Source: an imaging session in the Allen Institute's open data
# A restless eye and a changing cast of cells in layer 2/3 of mouse visual cortex

A mouse with its head fixed in front of a screen is often assumed to see the same thing each time a picture is repeated. This mouse did not. Its gaze ranged over about 17 degrees and could rest off-centre for a minute or more, and the neurons of its visual cortex reported whatever the eye had landed on. A large shift of gaze changed their response to a film more than half an hour of elapsed time did.

Gaze was one of three things that decided which cells were active. Each set of images drove its own small set of neurons hardest. Running doubled the responses of some cells and quieted others, and the boost vanished in pauses too brief for the pupil to shrink. A few dozen cells did their most striking work when there was apparently nothing to see.

## The circuit and the experiment

Layer 2/3 of the primary visual cortex (V1) receives visual signals mainly through layer 4 and passes them on to higher visual areas. Other work has shown that its excitatory pyramidal cells fire sparsely, under strong local inhibition. Each has a receptive field, a small region of the visual scene in which stimuli can drive it. Two kinds of inhibitory neuron matter below. Somatostatin cells pool activity over a wide area and inhibit pyramidal cells. VIP cells inhibit the somatostatin cells and become active during running. Neither kind was recorded here.

The session comes from the Allen Institute's V1 Deep Dive project. The mouse, a 163-day-old male, carried the calcium indicator GCaMP6s in its excitatory neurons. Six planes between 146 and 226 micrometres deep were imaged six times a second for an hour. Many cells appeared in more than one plane, and 2,066 outlines reduced to 1,429 distinct cells. "Activity" below means firing inferred from calcium, which can miss isolated spikes and blurs timing by a few tenths of a second.

The mouse had no task. It saw drifting gratings, either filling the screen or confined to a patch, as well as flashed light and dark spots, photographs, eight showings of a two-minute film, and five minutes of plain grey. It ran for 26% of the time, at a median of 31 cm/s, and its pupil area doubled when it did. Usefully, it both ran and rested during gratings, spots, film and grey.

## The cells see what the eye points at

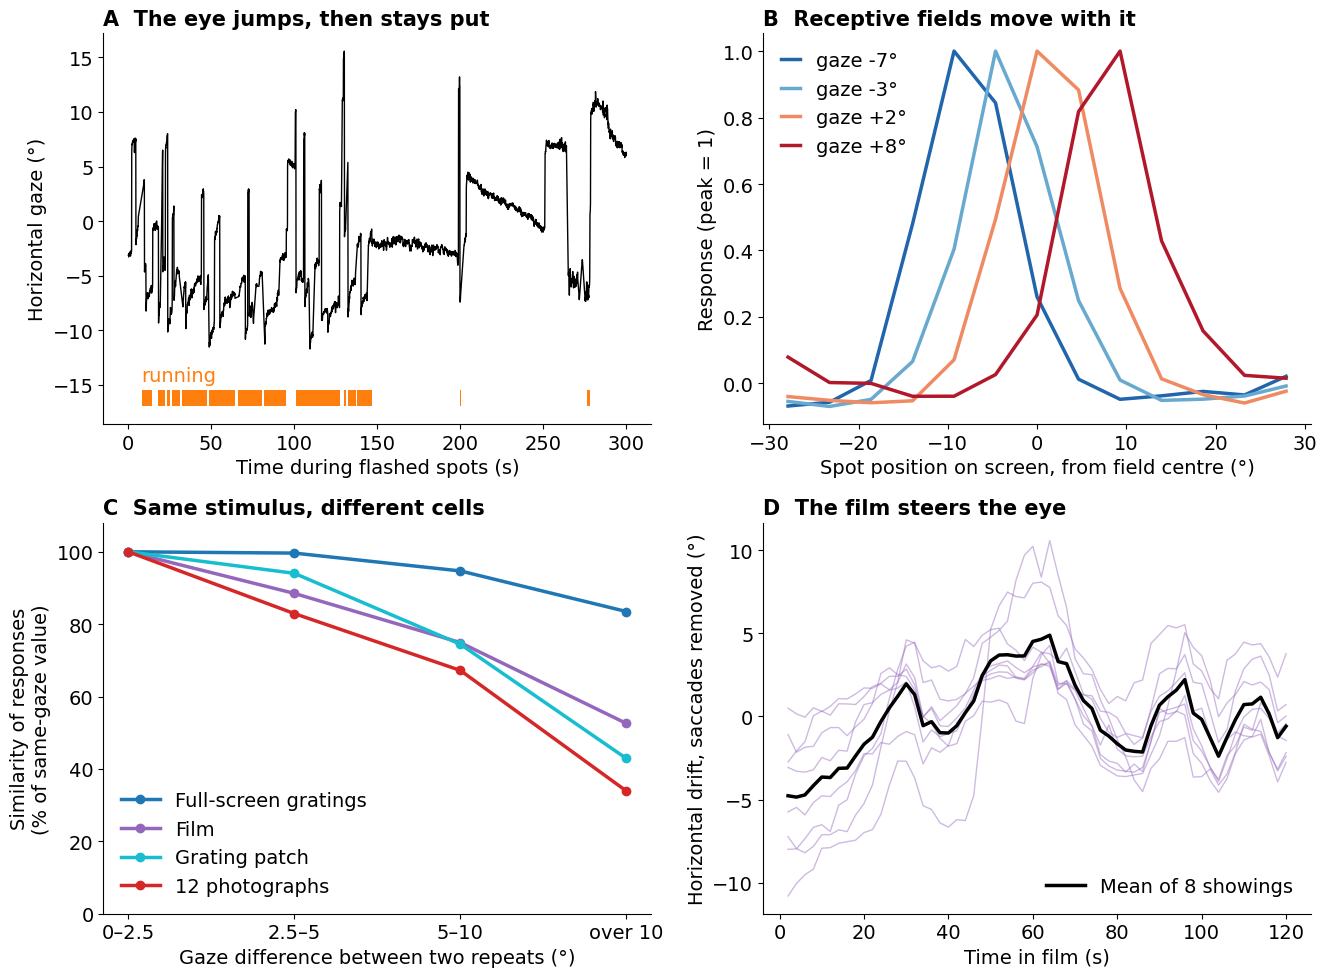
**1. Receptive fields travel across the screen with the eye.** The eye made 317 detectable saccades, or rapid jumps, with a median size of about 7 degrees. Nine in ten were mainly horizontal. They came 12 times a minute during running and twice a minute at rest (panel A). Rest did not keep the eye centred, because after a jump it stayed put or crept back over tens of seconds.

The receptive fields went along. Between the quarter of the spot flashes with gaze furthest to one side and the quarter with gaze furthest to the other, the average field moved about 15 degrees across the screen, more than one and a half spot widths (panel B). The shift per unit of eye movement was the same in running and at rest, and in two blocks 20 minutes apart. The eye camera had no calibration of its own, so all eye angles here assume that fields move one-for-one with the eye and that the spots had their standard width of 9.3 degrees.

When spots were located relative to the screen, 211 cells had a detectable field. When they were located relative to the eye, 282 did, half preferring light spots and half dark. A cell's best location then explained twice as much of its response in a separate block, 6.3% of the variance instead of 2.9%. Eye positions borrowed from the wrong moments made the prediction worse.

The mechanism is no mystery, since V1 is known to be wired as a map of the retina. What this session adds is the size of the effect. A quarter of the mappable cells were hidden by the animal's own eye movements.

**2. A large shift of gaze changes the response to a scene more than half an hour does.** Two showings of the same moment of film evoked moderately similar patterns across the responsive cells. In the resting mouse the patterns correlated at 0.27 when gaze matched to within 2.5 degrees, and at 0.14 when it differed by more than 10 degrees. For a set of twelve repeated photographs the correlation fell from 0.22 to 0.08 (panel C).

Time mattered less. With gaze matched, film showings a few minutes apart correlated at 0.28, and showings half an hour apart at 0.24. Showings a few minutes apart with a large gaze difference reached only 0.16. The effect of gaze remained after allowing for pupil size and elapsed time.

Gratings suggest why. A full-screen grating looks much the same wherever the eye points, and its response pattern changed little with gaze, from 0.69 to 0.60. A grating patch has edges that slide across receptive fields, and its pattern fell from 0.59 to 0.26. Each of these large-shift values rests on only a few dozen pairs of trials. Still, the contrast favours a simple cause, a changed image on the retina, over an internal signal of eye position.

Slow change in cortical responses is often called representational drift, and running and arousal are known to contribute to it (Sadeh and Clopath, 2022, eLife). In this mouse, gaze was a further source of apparent instability. It was far from the only one, since responses varied a great deal even with the eye in the same place.

**3. The film itself steers the eye.** Between saccades the eye drifted along a similar path on every showing of the film (panel D). The drift was slow, typically 0.3 degrees per second, but it added up to an excursion of about 9 degrees. Its horizontal velocity correlated at 0.63 between showings and its vertical velocity at 0.48, whereas showings shifted in time gave no more than 0.15. The path survived running. Changes in pupil size did not repeat between showings, so they cannot account for it.

Full-screen gratings also pulled the eye, by about 1.3 degrees in two seconds, in a direction set by their motion. The patch had a tenth of that effect. This is the signature of the optokinetic reflex, in which direction-selective retinal cells detect slow, wide-field motion and drive the eye through the brainstem (Harris and Dunn, 2023, eLife). The eye was probably following the film's camera movements, though the film was not available to confirm it. If so, the cortex received a version of the film already shifted by a reflex, in much the same way each time, with irregular saccades on top.

## Each stimulus has its own cells

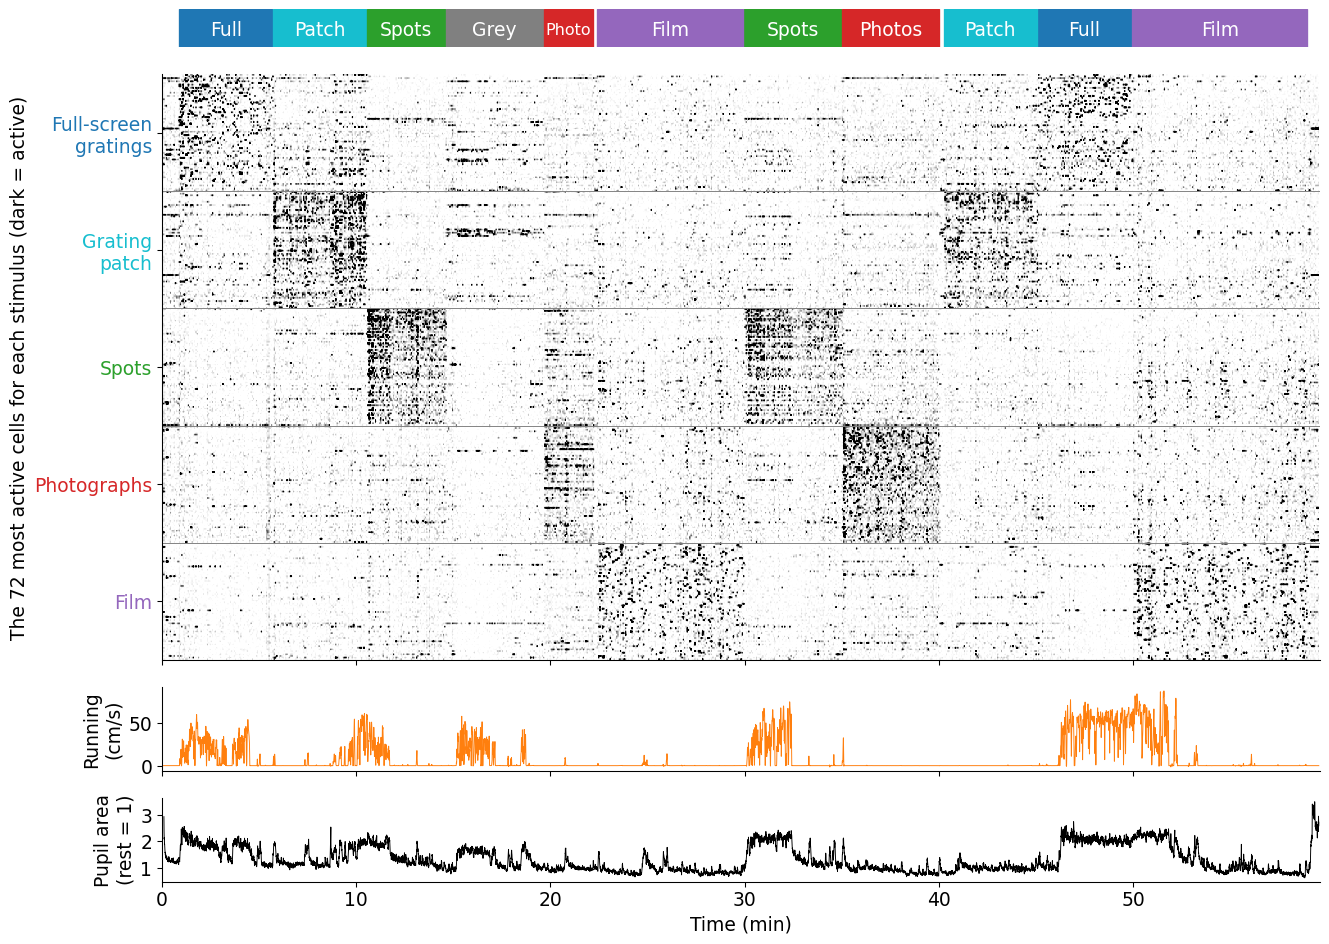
**4. A cell's response to one kind of stimulus says little about its response to another.** Full-screen gratings evoked reliable, selective responses in 23% of cells, the patch in 19%, spots in 20%, photographs in 28% and the film in 44%. Chance would give about 1% for each. In all, 79% of cells responded to something, but only four cells responded to all five.

The figure follows the most active 5% of cells for each stimulus, chosen from its first block, or from the first half of the long photograph block. When that stimulus returned, as much as 45 minutes later, 70% of them were again among the most active, and together they supplied nearly a fifth of all activity. Under a different stimulus only 9% were among the most active, close to the 5% expected by chance. Running does not explain the separation, since at rest the values were 62% and 11%. The groups were intermingled, and neighbouring cells shared a group no more often than chance.

These are not mutually exclusive cell classes. Cells tuned to gratings followed the film as often as other cells did, 43% against 45%. Membership also depended on the particular images shown. The first and second minutes of the film shared only 26% of their most active cells, and full-screen gratings of different orientations only 12%, although two large sets of photographs shared about half. Each stimulus seems to draw almost independently from the same pool. A likely mechanism is that each cell needs a particular combination of features to overcome inhibition, and that any one set of images supplies it for only a few cells.

Even the two kinds of grating shared just 23% of their most active cells. Of 264 cells with grating tuning that held across blocks, 68 responded at least three times more to the patch, and 75 at least three times more to the full screen. The mouse happened to run on most full-screen trials and few patch trials, but over nine in ten such cells kept their preference on separate trials at rest. There, the typical patch-tuned cell kept about a fifth of its response when the grating filled the screen, and the typical cell tuned to the full screen kept about two fifths when it shrank.

Preference for the patch is the familiar surround suppression, to which somatostatin cells are known to contribute (Adesnik and colleagues, 2012, Nature). Preference for the full screen may be partly geometry. Only about a dozen such cells had a mapped field, but about half of those fields lay more than 15 degrees from the centre of the patch.

## What running does depends on what is on the screen

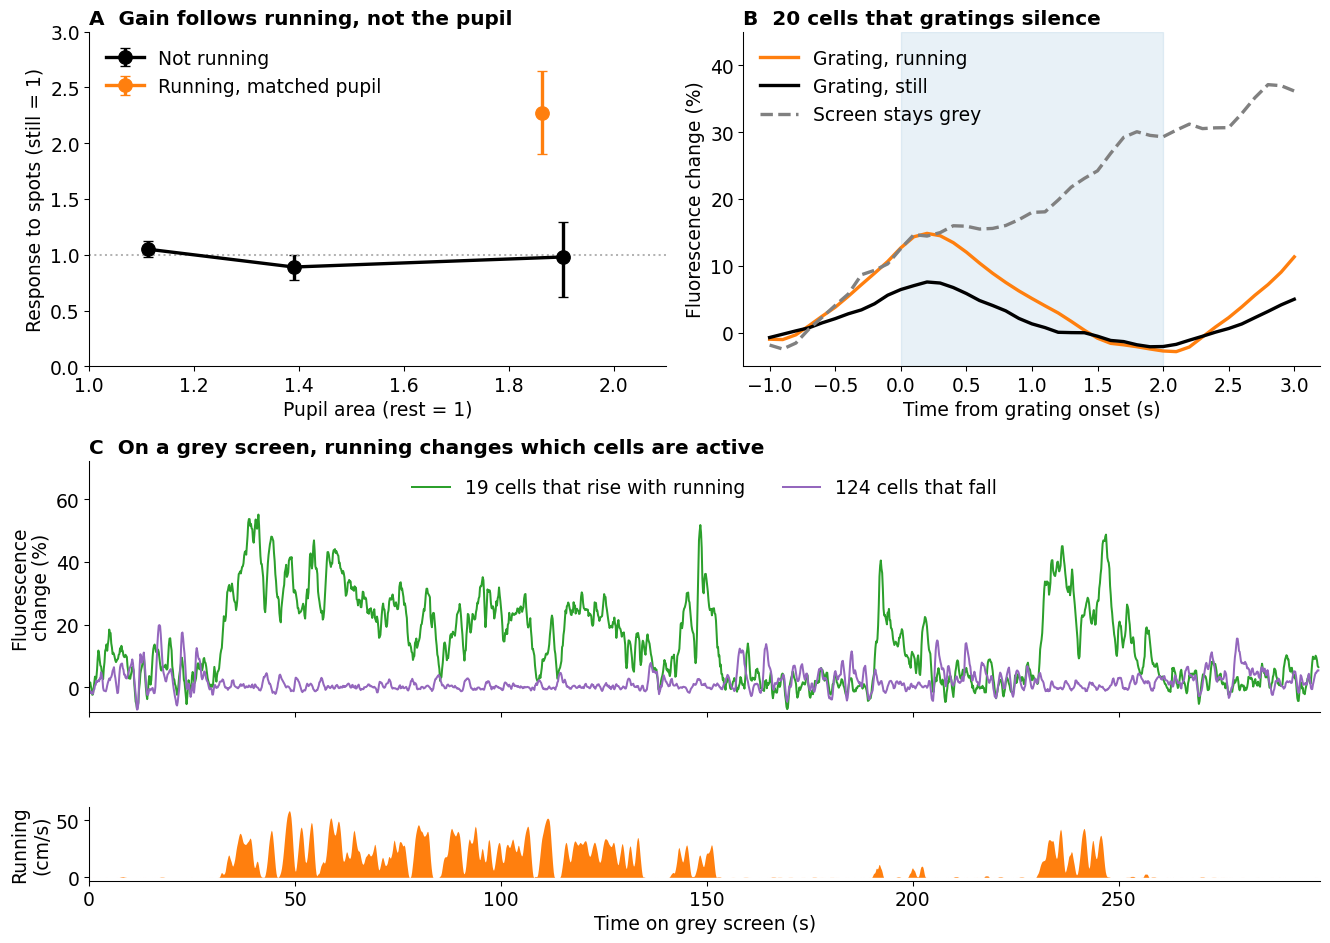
**5. Running doubles responses to spots, and the gain ends before the pupil shrinks.** With gaze taken into account, a spot in a cell's receptive field evoked 2.2 times as much activity during running as at rest (95% interval 2.0 to 2.6). Of the 282 mapped cells, 81% responded more, while 7% lost over half their response. The gain appeared in both blocks. It was still 1.8-fold when all the glow from the surrounding tissue was subtracted. Stimuli that filled the screen gained less, about 1.3-fold for the film and 1.4-fold for a cell's preferred grating. Responses to the patch grew about twofold, although it had only 23 running trials.

The gain for spots behaved like a switch. It was 2.1 below 25 cm/s and 2.1 above 40 cm/s. In the first three seconds after the mouse stopped, it was already back to 1.0. These pauses separate running from pupil size, because the pupil was still wide. At nearly the same pupil area, the gain was 2.3 in the running mouse and 1.0 in the stationary one (panel A; the interval for the latter, from 85 flashes, is 0.6 to 1.3). Smaller dilations at rest brought no gain either.

Extra light through a wider pupil thus cannot explain the gain, and neither can a slowly fading state of arousal. A fast arousal signal that the pupil reports late remains possible. One proposed route is that running excites VIP cells, which release pyramidal cells from somatostatin inhibition. Other work shows that this account is incomplete, because somatostatin cells can also become more active with running during visual stimulation (Pakan and colleagues, 2016, eLife; Dipoppa and colleagues, 2018, Neuron). Here too the effect depended on context. A cell's modulation by running correlated at 0.44 between the two spot blocks, but at only 0.16 to 0.34 between different stimuli.

**6. On a grey screen, running favours a few cells, many of which gratings silence.** With no pattern to see, running did not raise overall activity. It lowered it by 22% in the first part of the grey period and left it unchanged in the second. At rest many cells fired together in irregular waves. Running flattened the waves and more than halved the mean correlation between pairs of cells. That correlation was only 0.029 at rest, and most of it came from the shared glow of the surrounding tissue. In 124 cells activity reliably dropped by more than half. In just 19 it reliably more than doubled, and these few supplied a fifth of all the activity measured during running (panel C).

Separately, 20 cells, 1.4% of the population, were strongly suppressed by full-screen gratings. They fired in the one-second grey gaps and fell to a tenth of that level while a grating was on (panel B, shaded). Their fluorescence dropped while that of the surrounding tissue did not. They were not simply marking the end of each grating. When a grating was omitted their signal kept climbing, and through the five minutes of grey they were nine times as active as the average cell.

The two small groups overlapped heavily, with ten of the 19 running cells among the 20 suppressed cells. Much of that is expected, because suppression shows only in a cell that fires on grey, and the mouse ran through most of the gratings. Other cells equally active on grey would give an overlap of about six. The shared neurons were at their most active when the mouse was moving and the screen was blank. During running with the film or the spots, the running cells reached only a quarter to a third of their grey-screen level.

Such "suppressed-by-contrast" cells have long been reported as 1 to 5% of visual neurons, and in V1 many of them are VIP cells (Millman and colleagues, 2020, eLife). The ones here were labelled through an excitatory-cell gene. A plausible mechanism is a running-related excitatory input that is cancelled by visually driven inhibition. One could guess that they signal movement without the visual motion that should accompany it. But the screen was never coupled to the wheel, so this session cannot test that.

## Cells that fire when the screen seems to go dark

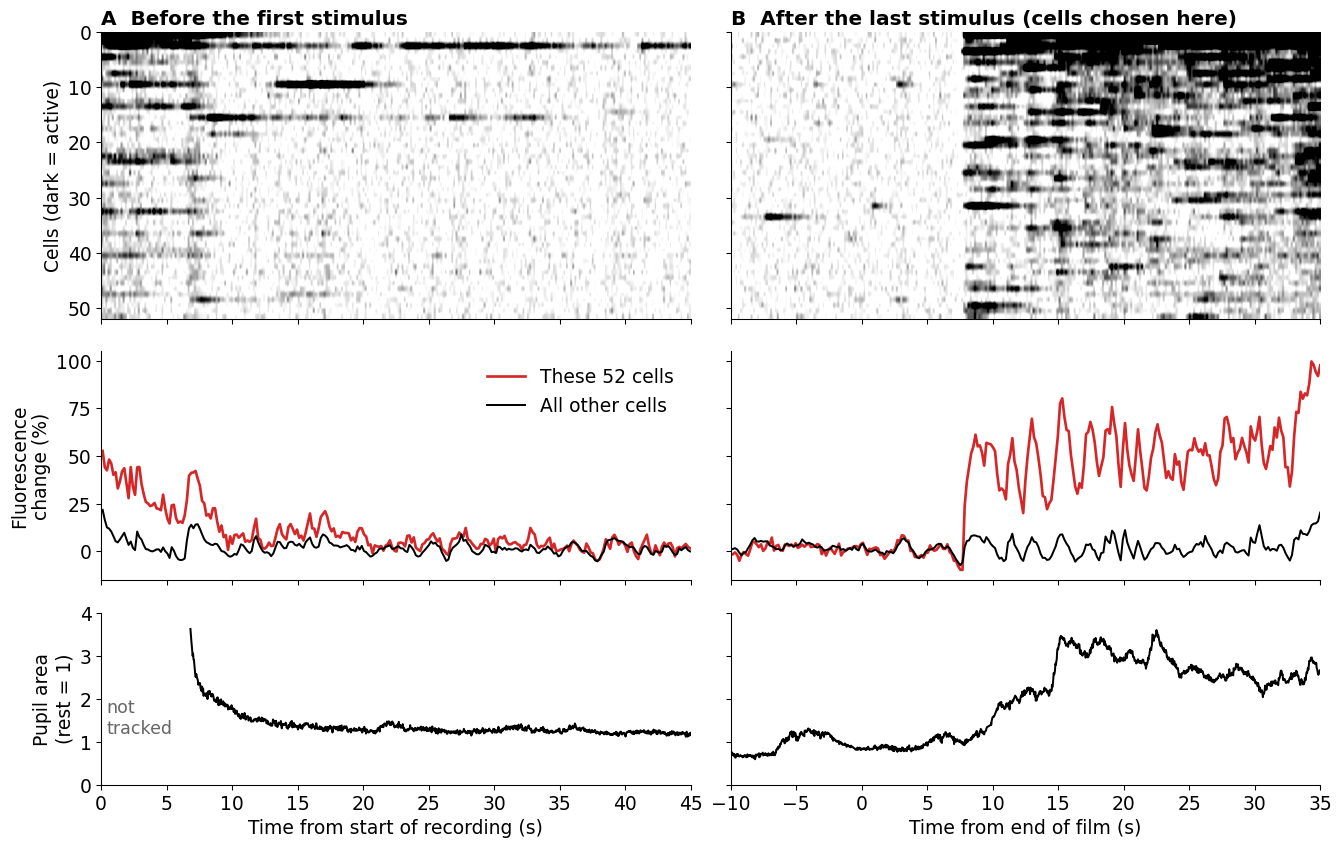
**7. Another small group became intensely active after the stimuli had ended.** About eight seconds after the last frame of film, a group of cells lit up within half a second. In all, 52 cells, 3.6% of the population and spread through all six planes, were strongly active over the remaining 27 seconds of the recording. They reached 16 times their average activity, while the other cells stayed at 1.1 times theirs. The group pulsed about once every two seconds, in step with a weaker rhythm across the whole imaged tissue. Just after the onset the pupil began to widen, and it tripled in area, exceeding its usual size during running.

The likeliest explanation is that the screen went dark, although its state was not logged and the wheel was no longer being recorded. A single episode would be weak evidence, since a few other moments in the hour also picked out several dozen cells. But the start of the recording offers an independent test. In the first six seconds the same group was six to seven times as active as usual. About a third of its members at least doubled their activity, against 5% of all cells. It quieted as the pupil constricted sharply from a very wide state, as it would if a screen had just come on. Its activity at the end is therefore unlikely to reflect damage from an hour of imaging.

Arousal is a poor explanation too. When the pupil was wide during the experiment proper, these cells stayed at 0.9 times their average. Only one of them belonged to the 20 grating-suppressed cells, so a lack of pattern and an apparent lack of light engaged different neurons. Sustained input from the retina's OFF pathway, which signals dimming, is a reasonable guess at the cause. Only ten of the cells had mapped fields, too few to tell whether the group favours dark spots.

## What this adds up to

In this piece of layer 2/3, the identity of the active cells changed far more than the total amount of activity. Gratings, spots, photographs, film, a blank screen during running and probably darkness each brought forward a different few percent of the population, and so did different scenes of one film. Running set how strongly the visually driven cells answered, and the eye set which part of the scene they answered to. A cell that looked silent or unreliable was often waiting for another stimulus, or looking somewhere else.

All of this comes from one hour in one mouse, with only a handful of long running bouts. The dependence on gaze, the stimulus-specific groups and the running gain each repeated across separate blocks. The grey-screen and darkness findings rest on few cells and short episodes, and the inhibitory mechanisms are inferences from other work.

